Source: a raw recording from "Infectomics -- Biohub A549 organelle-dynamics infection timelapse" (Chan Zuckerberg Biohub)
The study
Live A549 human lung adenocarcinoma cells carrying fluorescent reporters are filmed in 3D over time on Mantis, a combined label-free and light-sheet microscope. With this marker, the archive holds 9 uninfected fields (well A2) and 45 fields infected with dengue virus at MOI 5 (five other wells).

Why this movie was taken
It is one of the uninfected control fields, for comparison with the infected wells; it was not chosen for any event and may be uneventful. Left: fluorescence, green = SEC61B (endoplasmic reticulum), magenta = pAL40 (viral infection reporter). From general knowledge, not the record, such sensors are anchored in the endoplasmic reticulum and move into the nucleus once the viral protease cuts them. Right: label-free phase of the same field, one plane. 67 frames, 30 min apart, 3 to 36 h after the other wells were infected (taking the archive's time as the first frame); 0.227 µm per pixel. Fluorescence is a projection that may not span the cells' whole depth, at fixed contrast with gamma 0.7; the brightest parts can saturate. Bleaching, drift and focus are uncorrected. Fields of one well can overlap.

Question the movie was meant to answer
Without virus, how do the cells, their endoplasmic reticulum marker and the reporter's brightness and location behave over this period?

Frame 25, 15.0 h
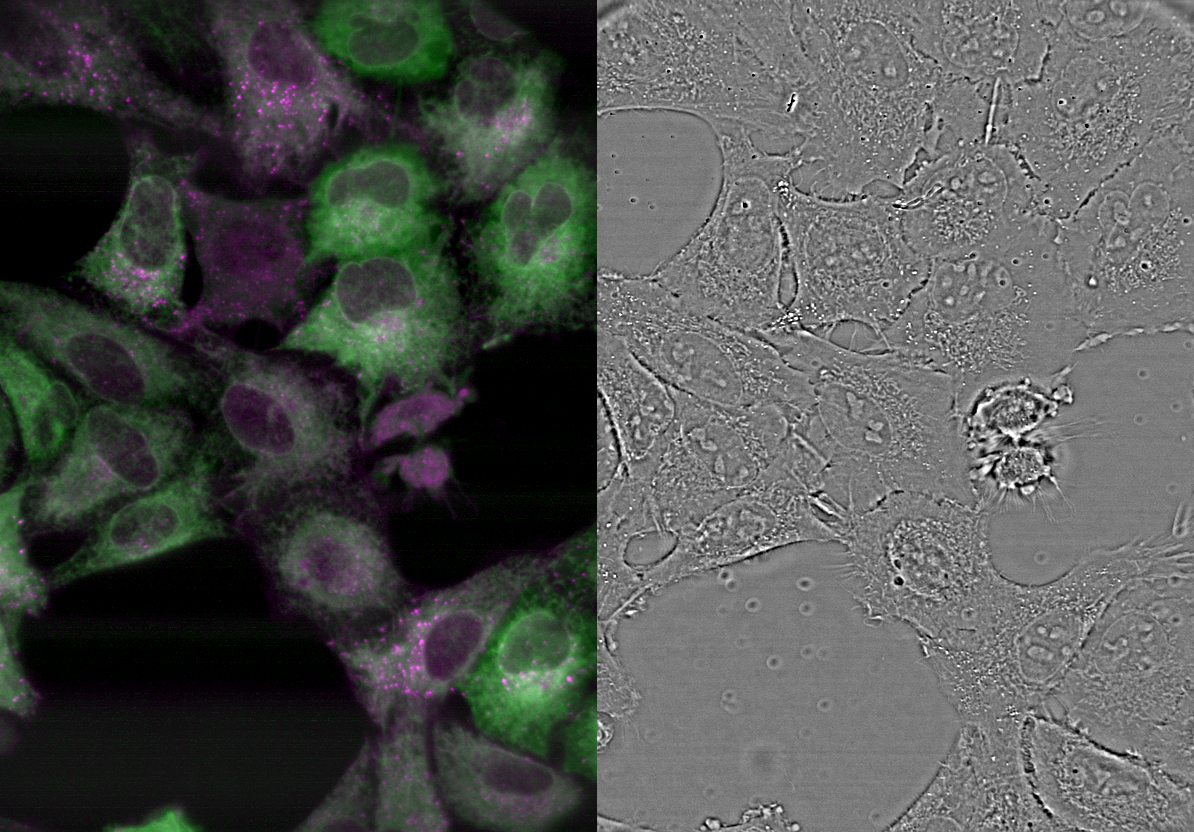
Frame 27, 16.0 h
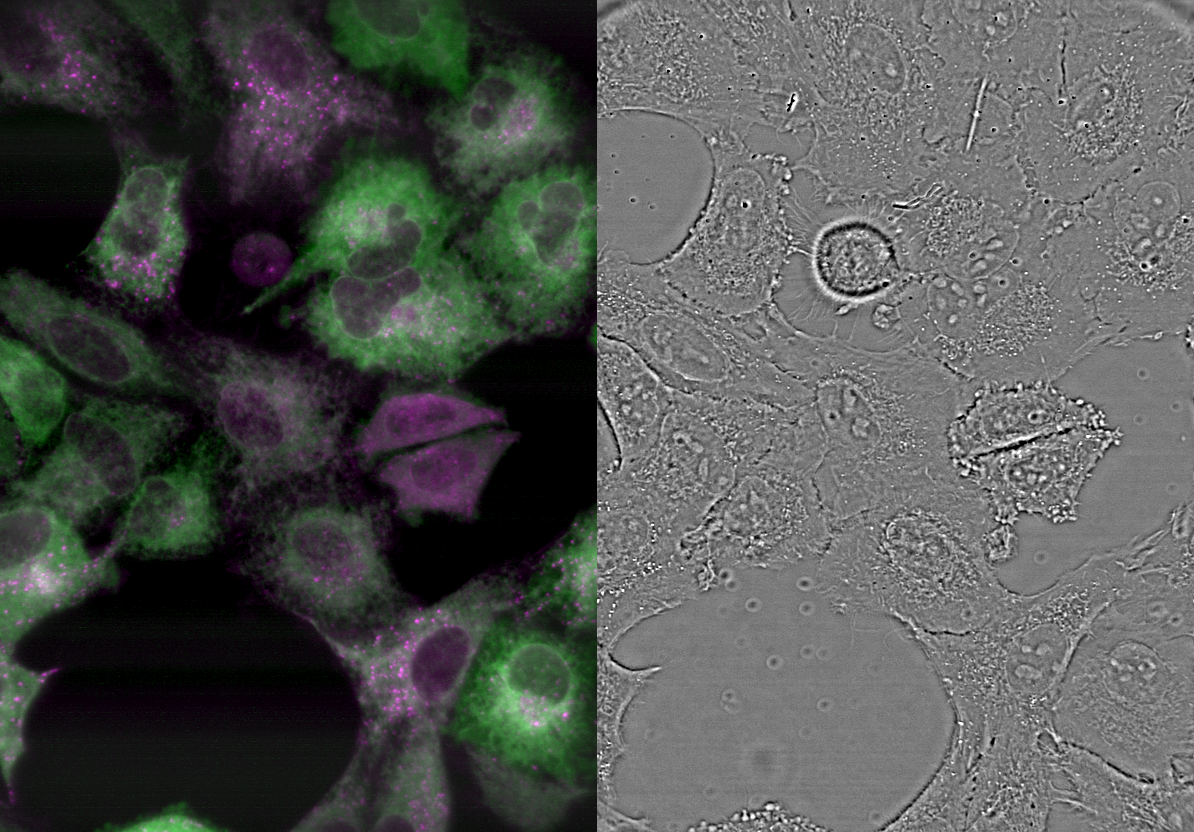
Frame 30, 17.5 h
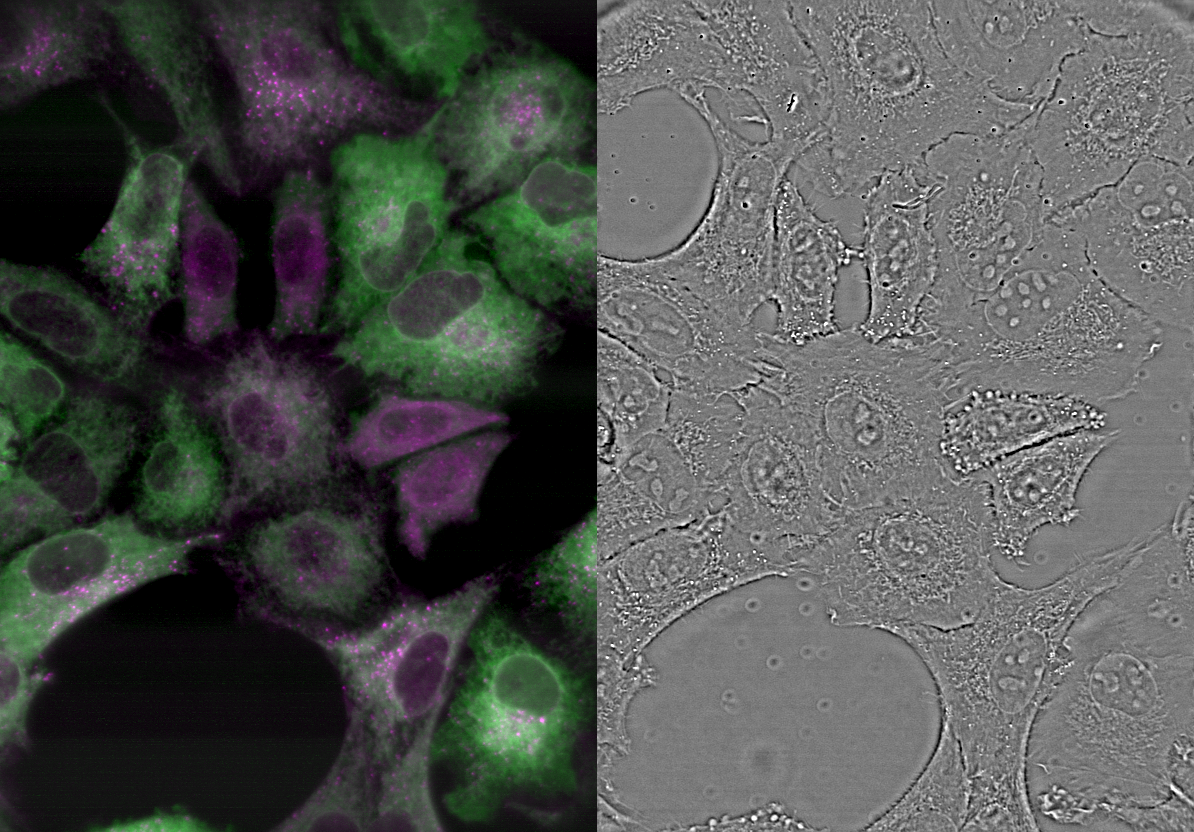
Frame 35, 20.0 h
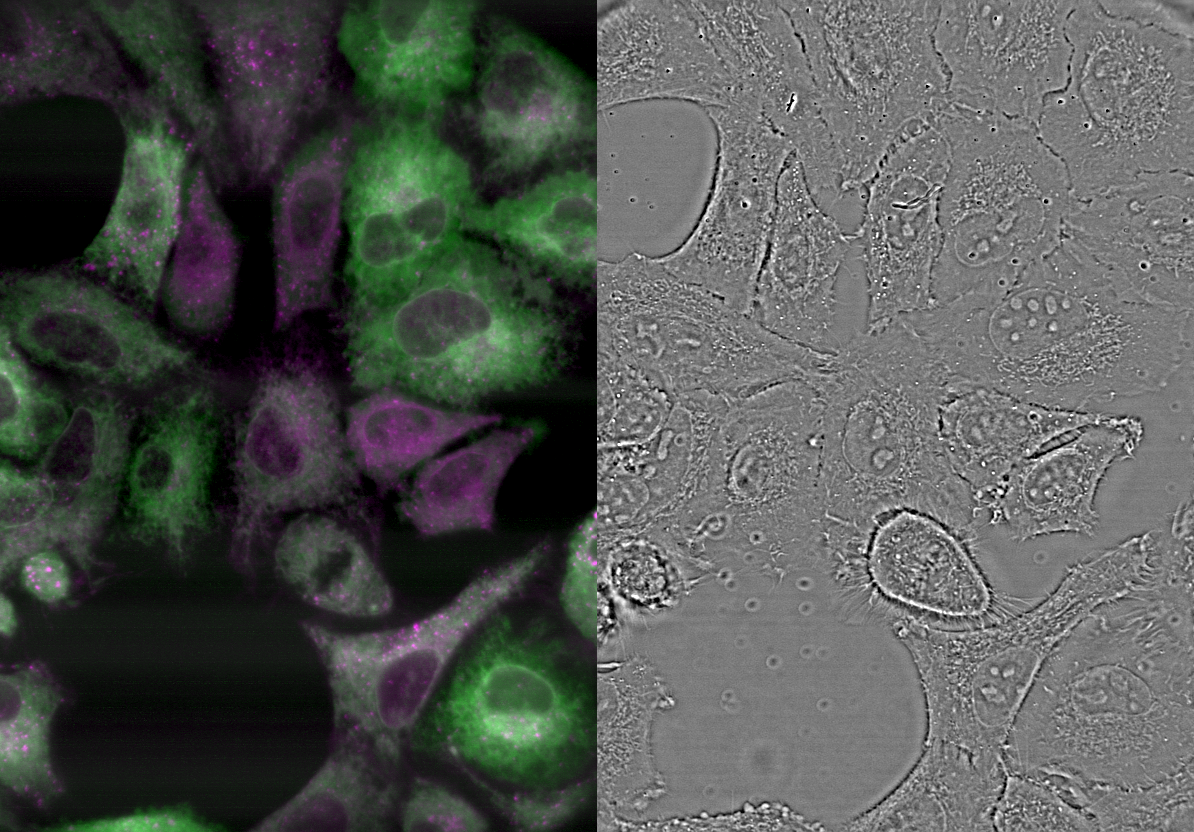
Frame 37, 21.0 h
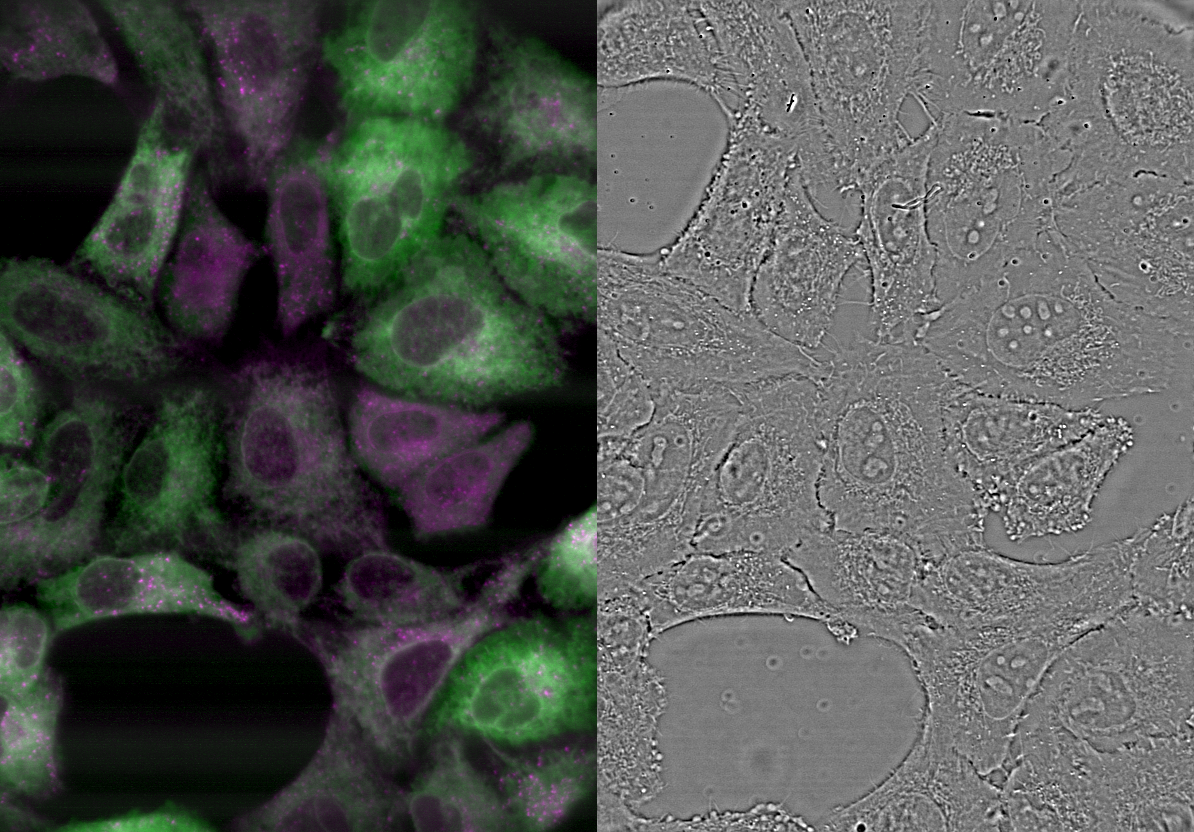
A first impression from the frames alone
One nucleus becomes two apparently separate nuclear bodies in a spread interphase cell, without mitosis. Frames: this daughter has a single, indented nucleus at 15 h. It narrows to two lobes by about 19.5-20 h. From 22.5 h there are two round, ER-rimmed bodies with dense ER between them, and two bodies can still be followed through most later frames. The cell stays flat throughout and never rounds. Neighbouring SEC61B-rich nuclei indent and recover within hours, but this one does not return to a single oval. Inference: a reversible cleft may have matured into stable separation, an amitosis-like nuclear fission or extreme lobing. Dense ER and a pAL40 cluster, possibly the centrosome and Golgi region, sit in the cleft. The alternatives are a thin nuclear bridge outside the projection, or a post-mitotic envelope defect that slowly opened.

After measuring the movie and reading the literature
A pinched nucleus can look like two
In one uninfected lung cancer cell, a folded nucleus looks split in two for hours, yet its halves appear joined again at two later times, so these pictures do not show that a nucleus divided without mitosis.

What cannot be tested comes first: with a projection, one phase plane and no chromatin marker, neither a broken nor an intact neck can be proved at every time. The claim kept is narrow: one cell, and stable separation from 22.5 h is not supported.

The cell is a daughter born at 14-14.5 h in an uninfected well. Its nucleus is indented from the start and from 20 h shows two SEC61B-free lobes. It does not round, and I saw no second mitosis or intruding nucleus. So the first reader's picture is real.

I measured the lowest SEC61B level to be crossed between the lobes (0 nucleus, 1 ER). The plainly single nucleus gave 0.00-0.21. At 22.5-23 h it gave 0.59-0.65, then 0.21 and 0.28 at 23.5-24 h, 0.72-0.87 at 27.5-29 h, and 0.13 at 29.5 h. The 28 control medians, from nuclei of different cells, touching sisters and a two-body cell, were 0.33 to 1.55. Thus 3 of 26 frames after apparent separation are clearly below every control, 2 are marginal, and 21 are within the control range. The 21 cannot tell a hidden neck from separation. A small nucleolus in the isthmus at 29.5-31.5 h supports joining, although it began in the lower lobe and could lie in a lobe touching the upper one.

Evidence against my reading is substantial. Phase shows granular cytoplasm entering the gap and no clear neck at f40 and f50-53. From f56 the neck is never seen open again (0 of 10 frames, 0.44-0.75), while ER contrast falls. Late separation is therefore open, and so, less likely, is early separation with later contact.

One nucleus in field_A_2_001002 shows how the projection could mislead: two discs with ER between (0.66-0.71, f23-26), then one smooth nucleus at f30 (0.02), without mitosis. Phase there shows a broad waist at f23-25 and a nearly closed one at f26. ER lying in a cleft above or below a neck could produce such gaps, since the archive's projection may not span the cell. Gamma was inverted before measuring; no averaging over time was done.

Cause is untested. The nearest opened paper, PMC5527285, already describes interphase nuclear deformation with pieces held by bridges after myosin phosphatase loss; PMC10858565 claims amitosis in cisplatin-treated A549. What remains new is small: opening and closing of a deep cleft followed in two untreated cells. The record has no paper, and a search for one found none.

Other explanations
1. Fission complete by 22.5 h, as first read, with the bodies later touching or overlapping: about 10%. For: 21 of 26 frames in the control range; phase gaps at f40 and f50-53; the small nucleolus starts in the lower body, so the isthmus could be a lobe of that body; faint boundaries at f55. Against: f42, f43 and f54 are lower than any control, including 5 measurements of touching sister nuclei.

2. Separation later, after about f58 (31.5 h): about 12%. For: 0.44-0.75 in all 10 measured frames from f56. Against: ER contrast is poor then and f54-55 shows a wide isthmus just before; the raw stack is needed.

3. Overlapping neighbour or missed mitosis: under 2%. No rounding, condensed chromatin or additional cell in the consecutive frames viewed; the mitosis at f56 is in the neighbour below.

4. Post-mitotic envelope defect: possible origin of the cleft, not excluded and not counted separately. The nucleus is already indented at f24; other fresh daughters are multilobed.

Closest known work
Nearest opened: PMC5527285 (passages). Same: interphase nuclear deformation and fragmentation without mitosis in cancer cells, A549 included for rupture, with most extruded pieces still joined by thin bridges and a minority detached. Differs: myosin phosphatase was removed; here cells are untreated and rupture was not tested.

PMC10858565 (passages). Same: live A549, claimed amitotic division. Differs: the A549 amitosis was reported at 12 µM cisplatin; here no drug, no cell division and no proven nuclear separation.

Not opened, abstract openings only: PMC516025, cytoskeleton and lobulation in HL-60, differs in being granulocytic differentiation; PMC4350100, post-mitotic lobulation, differs in YB-1 knockdown; PMC11394378, commentary on amitosis by budding and bursting in polyploid cells.

Left as new: only the time course of opening and closing in two untreated A549 cells.

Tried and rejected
- Single-placement index: replaced by medians over moved marks. f55 is 0.32, which is not clearly below the lowest control (0.33); the earlier comparison for it is dropped.
- A check returned no output; a check stopped with an error after the focal and 9 neighbour measurements; a check ran the rest. The tenth neighbour frame (f48, 1.15) was not repeated.
- Straight-line profile: rejected, it misses curved necks (0.64 at f29, a single nucleus).
- Saying that phase proves continuity in the repeat cell at f23-26: narrowed, because f26 looks nearly closed.
- field_A_2_002001 bright cell: divides by mitosis at f21-22, not a repeat; its sisters became a control.
- field_A_2_000000 two-body cell: starting state not followed, used only as an appearance control.
- f59 and f62 were not measured; f64 and f66 depend strongly on mark placement (10-90% range 0.42-1.01 and 0.38-1.01).

